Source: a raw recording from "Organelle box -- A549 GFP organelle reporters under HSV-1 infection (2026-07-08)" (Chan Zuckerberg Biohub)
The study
Live human lung adenocarcinoma A549 cells, each well carrying one GFP-tagged organelle marker, are left uninfected or given mCherry-tagged herpes simplex virus 1 (HSV-1) at MOI 3 and imaged on a spinning-disk confocal.

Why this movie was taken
It is one of 32 infected fields (wells B3, C3) filmed with this marker, beside 18 uninfected fields (A3, D3); nobody chose it for what it shows. Top left: GFP-TOMM70, mitochondrial outer membrane, a maximum projection that may not span the whole cell depth. Top right: label-free phase, reconstructed from brightfield, one plane. Bottom left: the virus's mCherry, which fills infected cells, one plane. Bottom right: Hoechst (DNA), one plane. Seven frames, at 0, 3, 6, 9, 12, 15 and 18 h after virus was added; 0.351 µm per pixel. Fluorescence is reduced in size, shown with gamma 0.7 and fixed contrast; the brightest parts can saturate. Bleaching, drift and focus are uncorrected. Cells can move, divide or detach unseen between frames, and fields of one well may overlap.

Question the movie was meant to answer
What, if anything, happens to mitochondria, cell shape, nuclei and viral mCherry signal over 18 h after HSV-1 is added, and how does this compare with uninfected fields?

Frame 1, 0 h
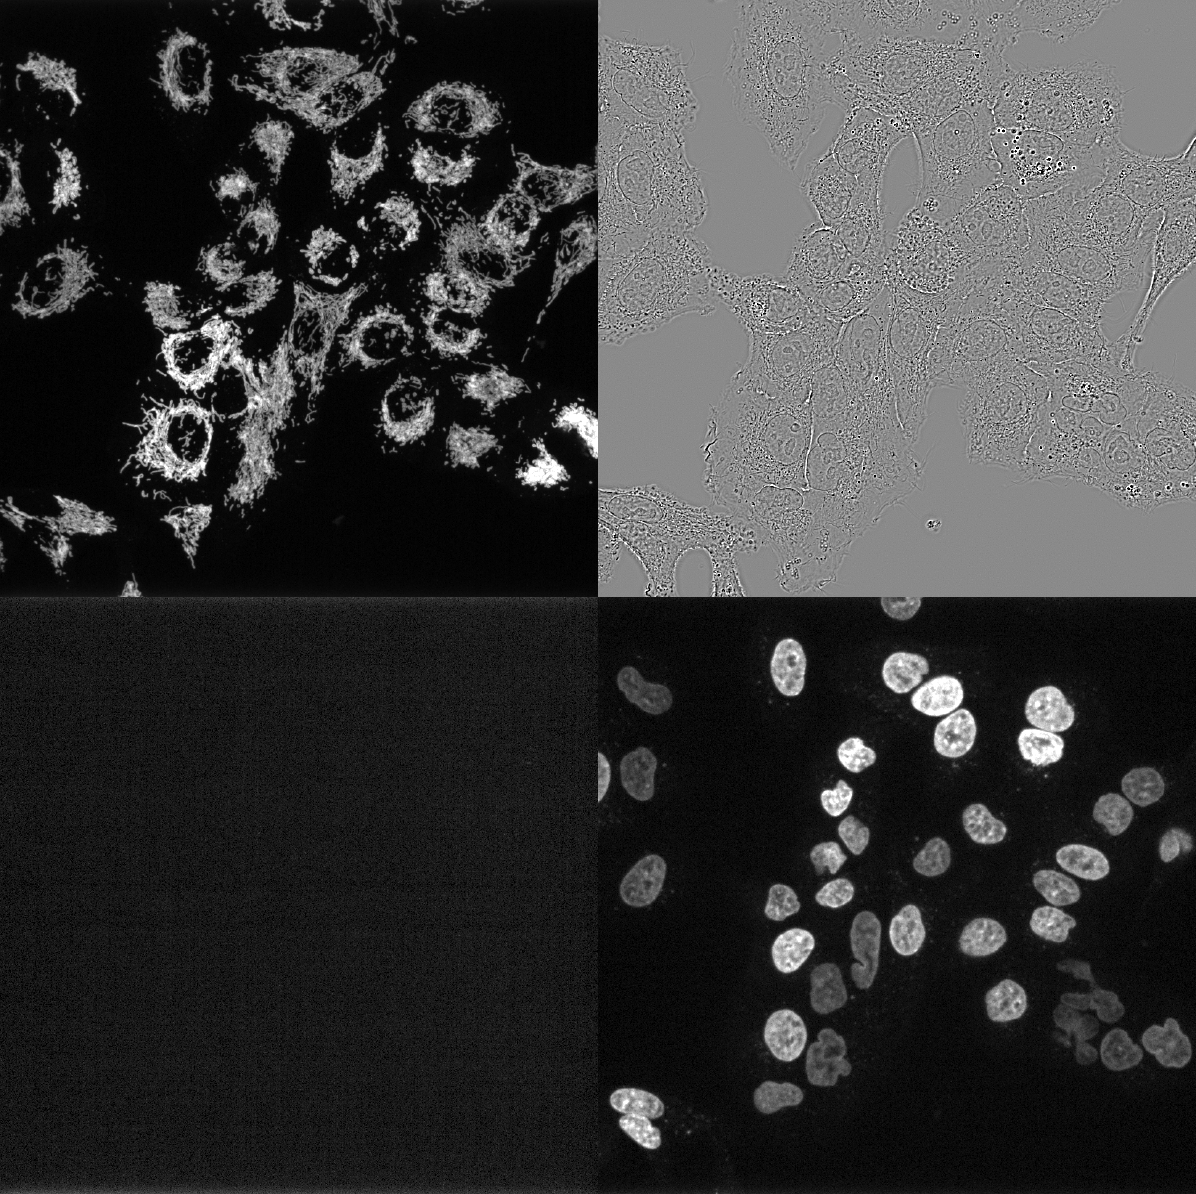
These A549 cells, an epithelial line from lung adenocarcinoma, are at their pre-expression baseline: virus has just been added, and mCherry shows only camera background, so no cell is yet making detectable viral reporter. The cells lie flat in connected islands with open borders, and phase shows intact edges and visible nuclear outlines.

TOMM70 is an outer-membrane receptor for imported mitochondrial proteins, so its GFP tag outlines the organelle. Most cells hold threads and short tubules gathered around the nucleus and thinning outward, as expected when fusion, fission and microtubule transport are in balance. Brightness differs widely between cells, probably through unequal GFP-TOMM70 expression. Most nuclei are smooth ovals with textured chromatin; some are indented. Near the island's edge a dim group of nuclear lobes surrounds two separate mitochondrial clumps, so it is probably two neighbouring cells with multilobed or fragmented nuclei, an abnormality that precedes any infection effect.

In other work, HSV-1 capsids travel along microtubules to nuclear pores and release DNA, which is transcribed in successive waves and replicated in compartments that push host chromatin aside. At MOI 3, about 95% of cells should receive at least one infectious unit if the titre holds for A549. The experiment asks whether mitochondria, nuclei and cell shape change as mCherry rises, beyond what uninfected fields show.

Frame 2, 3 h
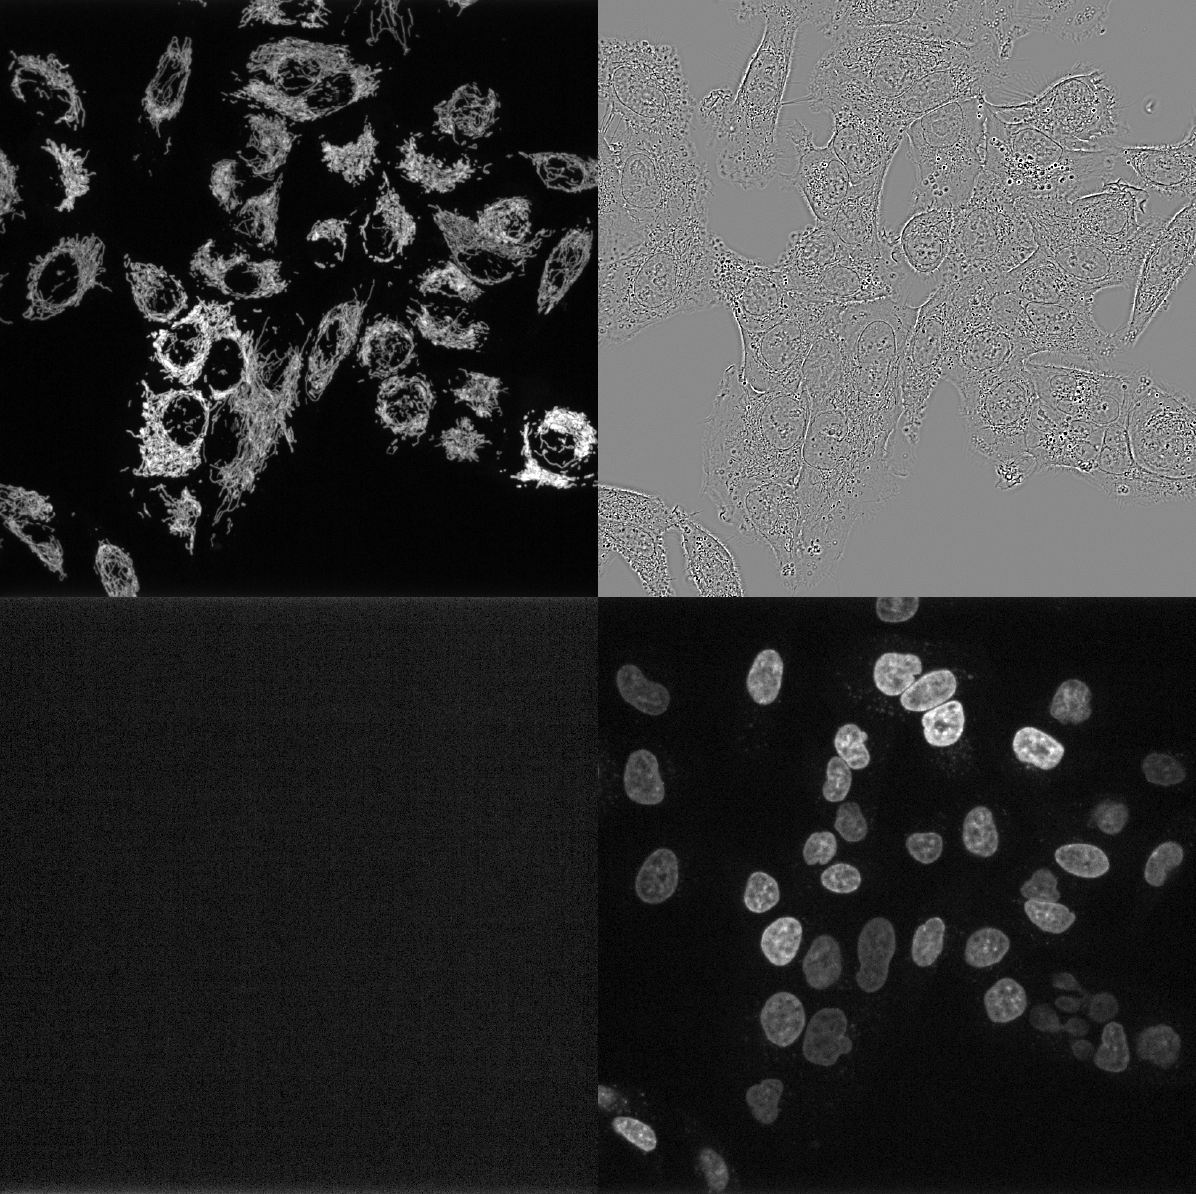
The infection, if established, is still silent at the level of the reporter: mCherry remains at camera background in every cell. Three hours fits entry and early viral transcription, before enough fluorescent protein has been made and matured, but it cannot show which cells carry viral genomes.

The mitochondria have nonetheless changed. Networks that held many short tubules now run as longer threads, with free ends falling from about 3.7 to 3.1 per 10 µm of tubule. Other infected fields show the same drop while two uninfected fields do not, so early infection, or the handling of the infected wells, may be shifting the balance toward fusion. There is no fragmentation or collapse.

The cells have shifted within the island, and some have narrowed into spindles with sharper phase edges, but together they still cover about three quarters of the field. Ordinary A549 migration can explain this, since uninfected cells rearrange too.

Hoechst falls by about half, more than the 20–31% lost in the uninfected fields, so bleaching alone may not account for it; dye handling or early chromatin change could add. Chromatin stays textured and is not pushed to the rim. The fragmented nuclei persist as more separate, rounded bodies, which favours multinucleated or micronucleated cells over rapid death.

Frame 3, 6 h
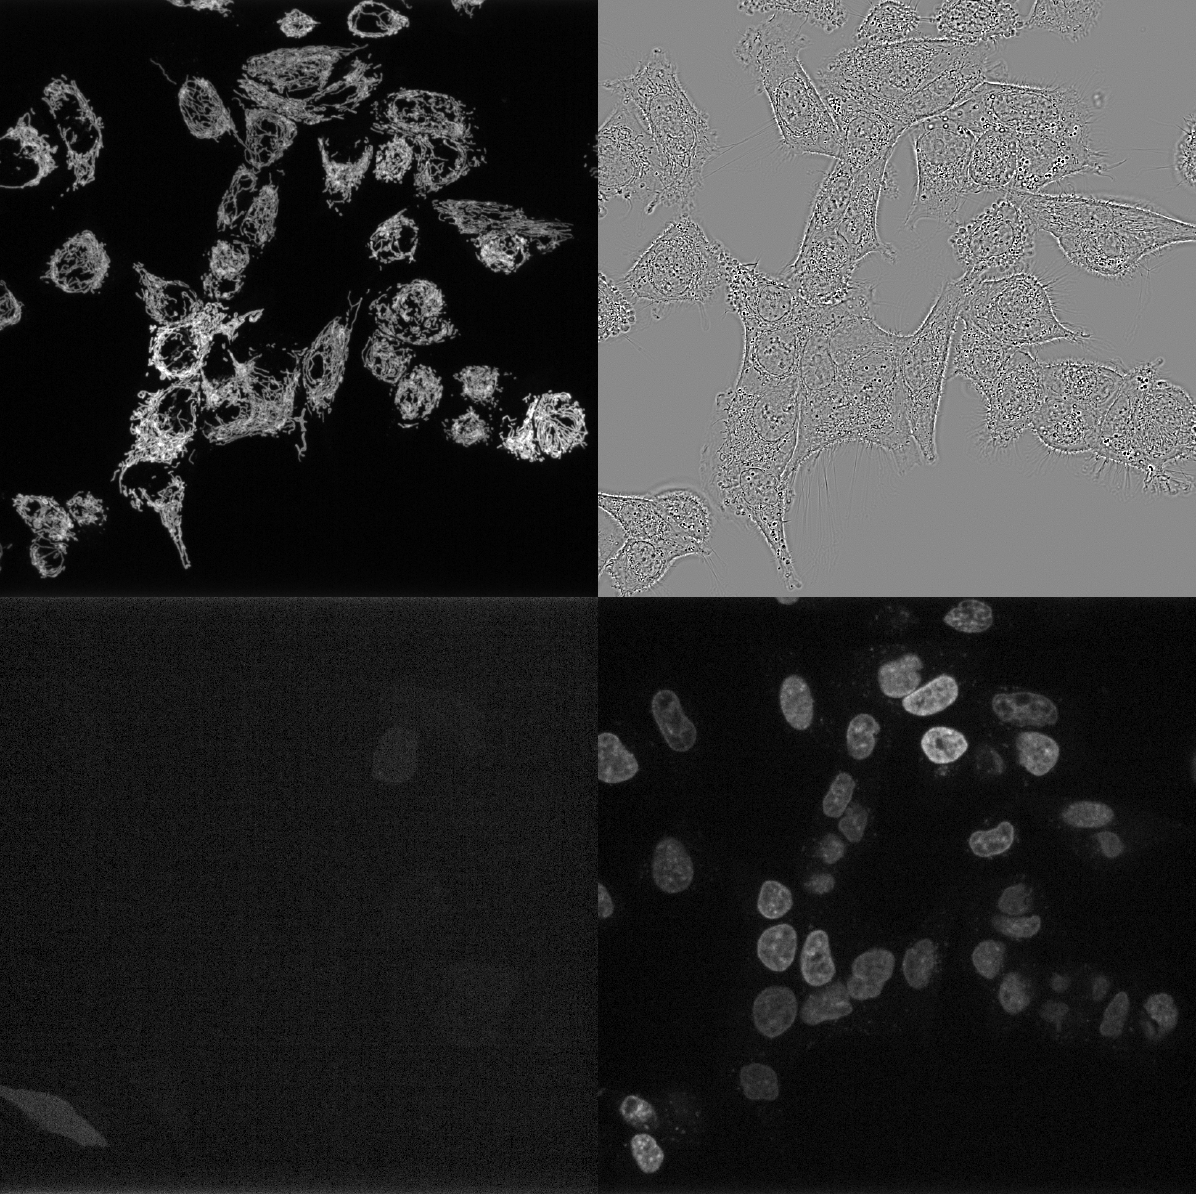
Viral gene expression has now become detectable: mCherry rises just above background in a spindle-shaped cell at the isolated group's edge and in a compact cell within the main island, with barely visible hints elsewhere. This uneven start probably reflects differences in genome dose, entry time or cell state; dark cells may already be infected.

Cells across the island have pulled in and narrowed, so that they cover about 65% of the field instead of 75%, leaving fine, hair-like fibres along free edges, probably retraction fibres anchored where membrane withdrew. Uninfected cells spread further over the same hours, so ordinary motility is an unlikely cause. Because mCherry-dark cells retract too, infection probably loosens adhesion before the reporter is detectable, though a difference between wells is not excluded.

Mitochondria stay long and thread-like as they follow this remodelling, with free ends at their sparsest. Several networks draw closer around nuclei, while one cell sends mitochondria into a tapering tail. The compact reporter-positive cell has a tight network, but so do dark neighbours.

A few nuclei show brighter rims and darker interiors, possibly early chromatin displacement, though normal texture or focal plane could explain it. The fragmented nuclei have faded, without showing whether their cells are dying.

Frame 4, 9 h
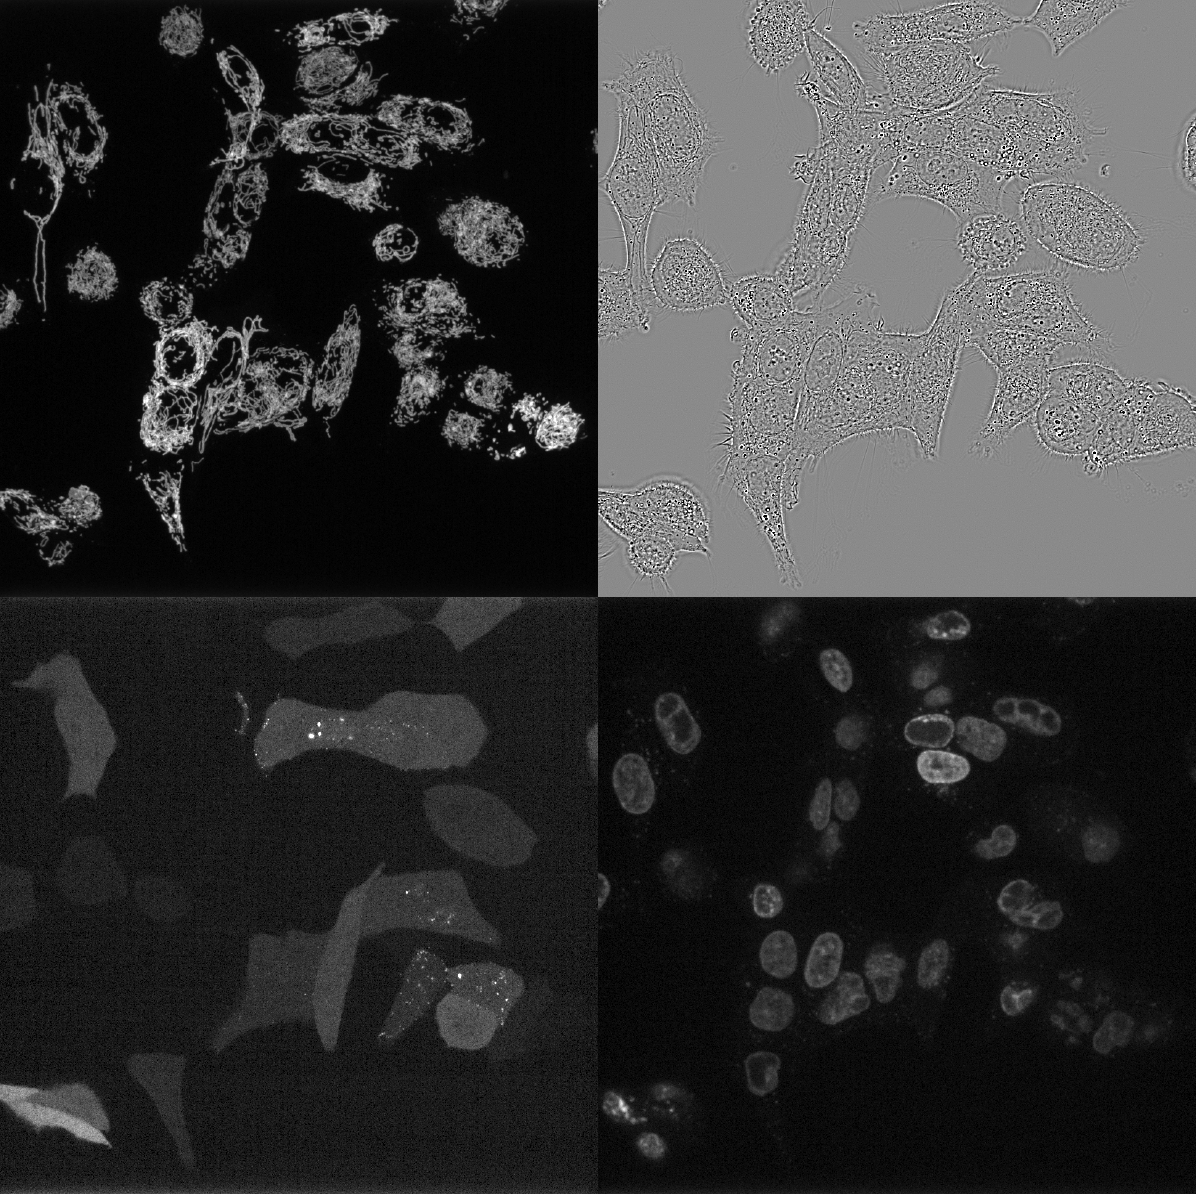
Most of the infected population now appears to be well into viral gene expression: mCherry has spread from two clear cells to over a dozen, and the spindle cell that lit early is among the brightest. Some positive cells also hold bright mCherry puncta. In two parts of the island several lie inside nuclei, in spaces cleared of chromatin, which suggests reporter gathering at viral sites rather than in lysosomes; in the flank cells many lie outside nuclei or along edges and could be vesicles or virus particles. Even signal across several nuclei in the upper island could mean cell fusion or simply similar expression in neighbours.

Several nuclei in positive cells show dark compartments edged by chromatin, strengthening the case for viral replication compartments over normal texture.

Mitochondria respond unevenly. Across the field they remain longer than at 0 h, but in two of the punctate cells networks look somewhat shorter and more broken, and a once-stretched cell has probably retracted into an oval packed with short tubules. Yet another positive spindle keeps long threads, as does a dark cell sending two down its thin process, so reporter level alone does not predict fragmentation.

The fragmented nuclei are clearer again, so their earlier fading was probably partly focus.

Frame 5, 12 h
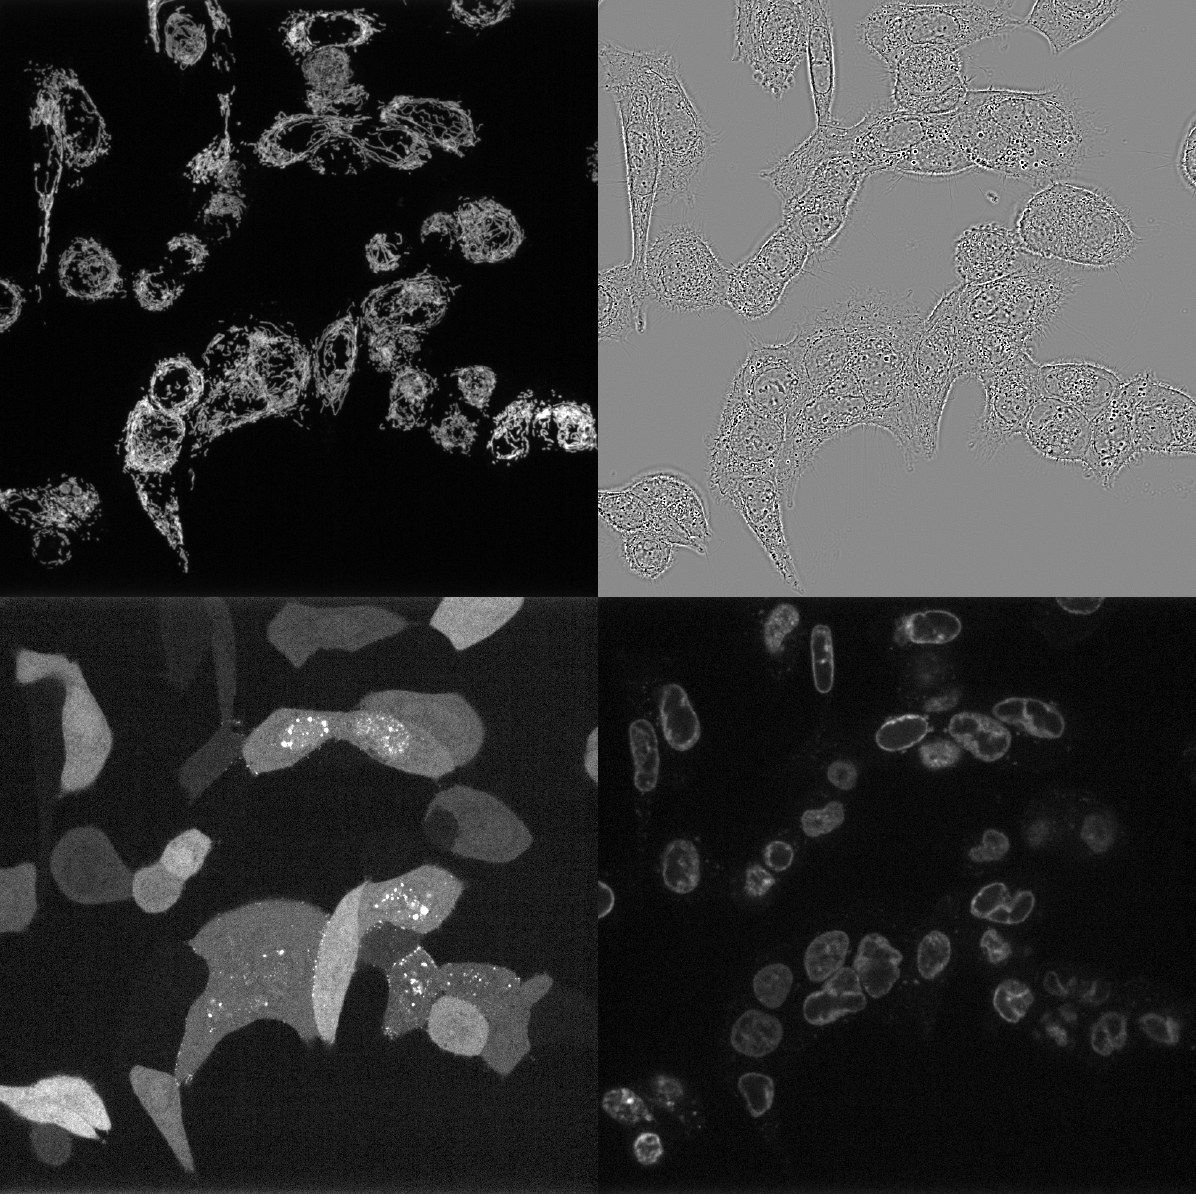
Viral gene expression is still accelerating: mCherry has climbed in nearly every positive cell, most sharply in two compact neighbours that were faint or undetectable at 9 h. In the upper-island pair and the upper punctate cell, the largest puncta lie inside the nuclei, where chromatin has cleared, while smaller ones line cell edges. Lysosomes cannot explain the nuclear ones. In other work tagged VP26 capsid protein aggregates in nuclei [PMC3432071], but this reporter's fusion partner is not stated.

Host chromatin now forms thin rims and septa around dark interiors in about half the nuclei, against 5% or fewer in two uninfected fields, consistent with expanding replication compartments. Two mCherry-dark cells keep evenly filled nuclei, a useful internal contrast.

The lower sheet has probably fused with a neighbour. At 9 h it held two nuclei beside a third in an mCherry-dark cell with a visible border; now the border is gone and signal over the third nucleus is about 85% of the sheet's. Rapid expression of its own is less likely.

Mitochondria begin to shorten again, with pieces and perinuclear rings or crescents in many cells, though upper-island cells retain long threads. Both dark cells have rings or baskets too, as do many uninfected cells, so this arrangement is not specifically viral. The upper island resolves into overlapping cells of different brightness, weakening my suggestion of fusion across it.

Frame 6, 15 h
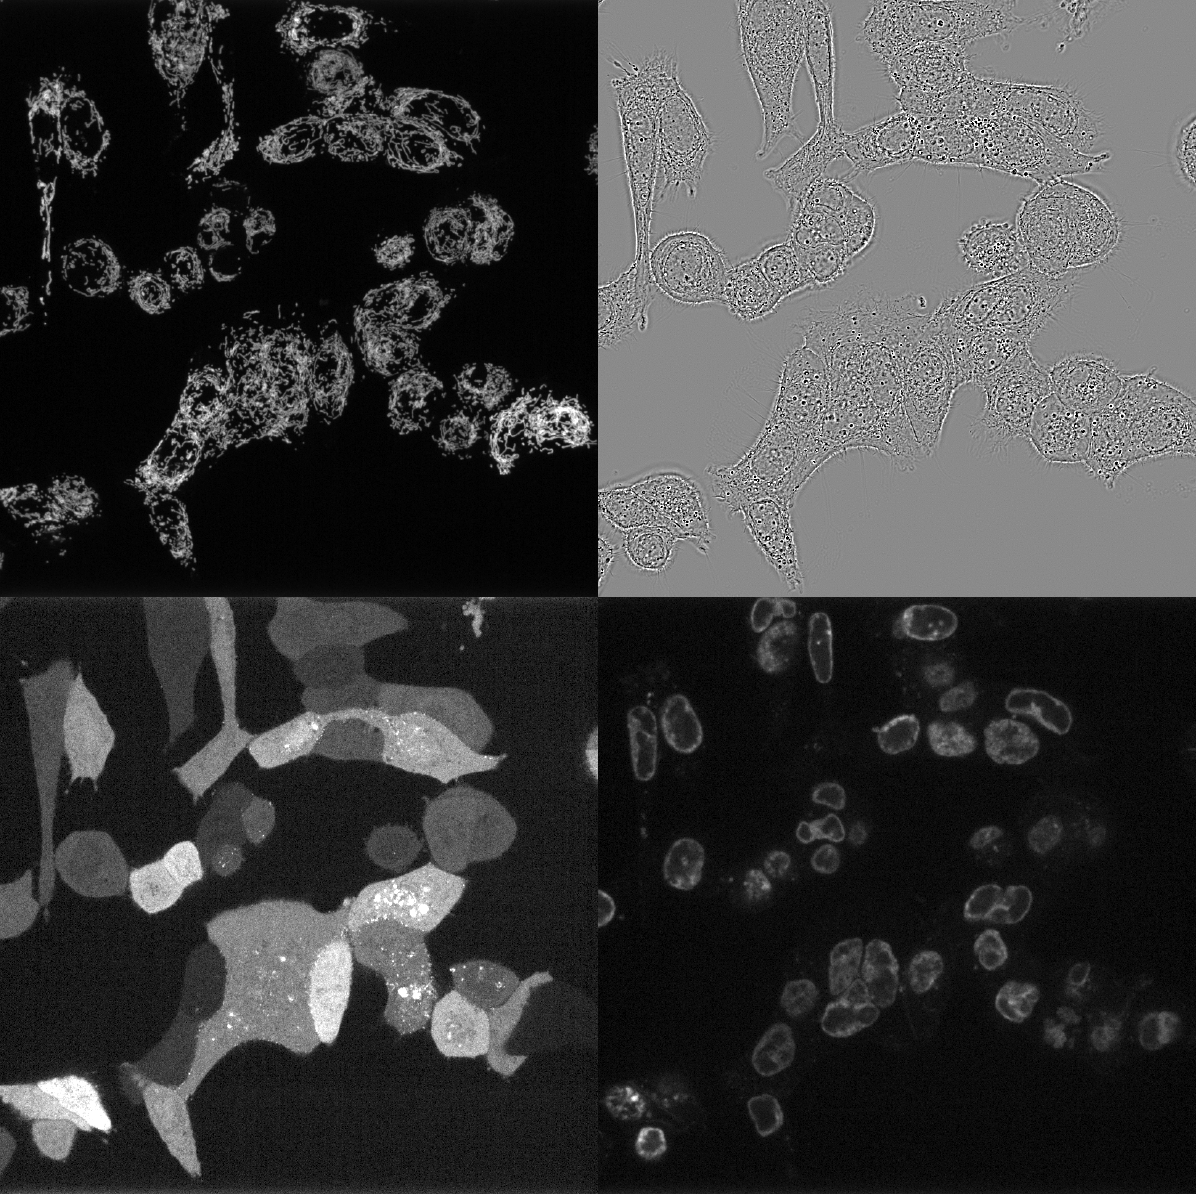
Viral expression is now reaching late-responding cells: the two dark cells flanking the lower sheet, the long left-hand spindle and several dim island cells have become faintly mCherry-positive. Slow first infections or spread from neighbours could both explain this. One of the formerly dark pair now has a rimmed, partly hollow nucleus, consistent with a replication compartment forming. Its neighbour's tight mitochondrial ring has loosened and spread, while its own network has opened into a looser outline, so tight rings are reversible rather than a committed viral step.

Several cells round up with sharper phase edges, and the bright spindle contracts into an oval, probably losing adhesion. A bright cell at the field's top edge is replaced by a ragged mCherry-positive fragment, suggesting death or detachment.

The three-nucleus sheet now has almost equal mCherry over all three nuclei beside sharply dimmer neighbours, as expected if its contents have mixed after fusion. In the large rounded pair, a formerly dark partner nearly matches its neighbour; fusion or its own expression could explain this. Puncta, many within the nucleus, enlarge in one lower cell but thin out in the nuclei of the upper pair, though focus may contribute.

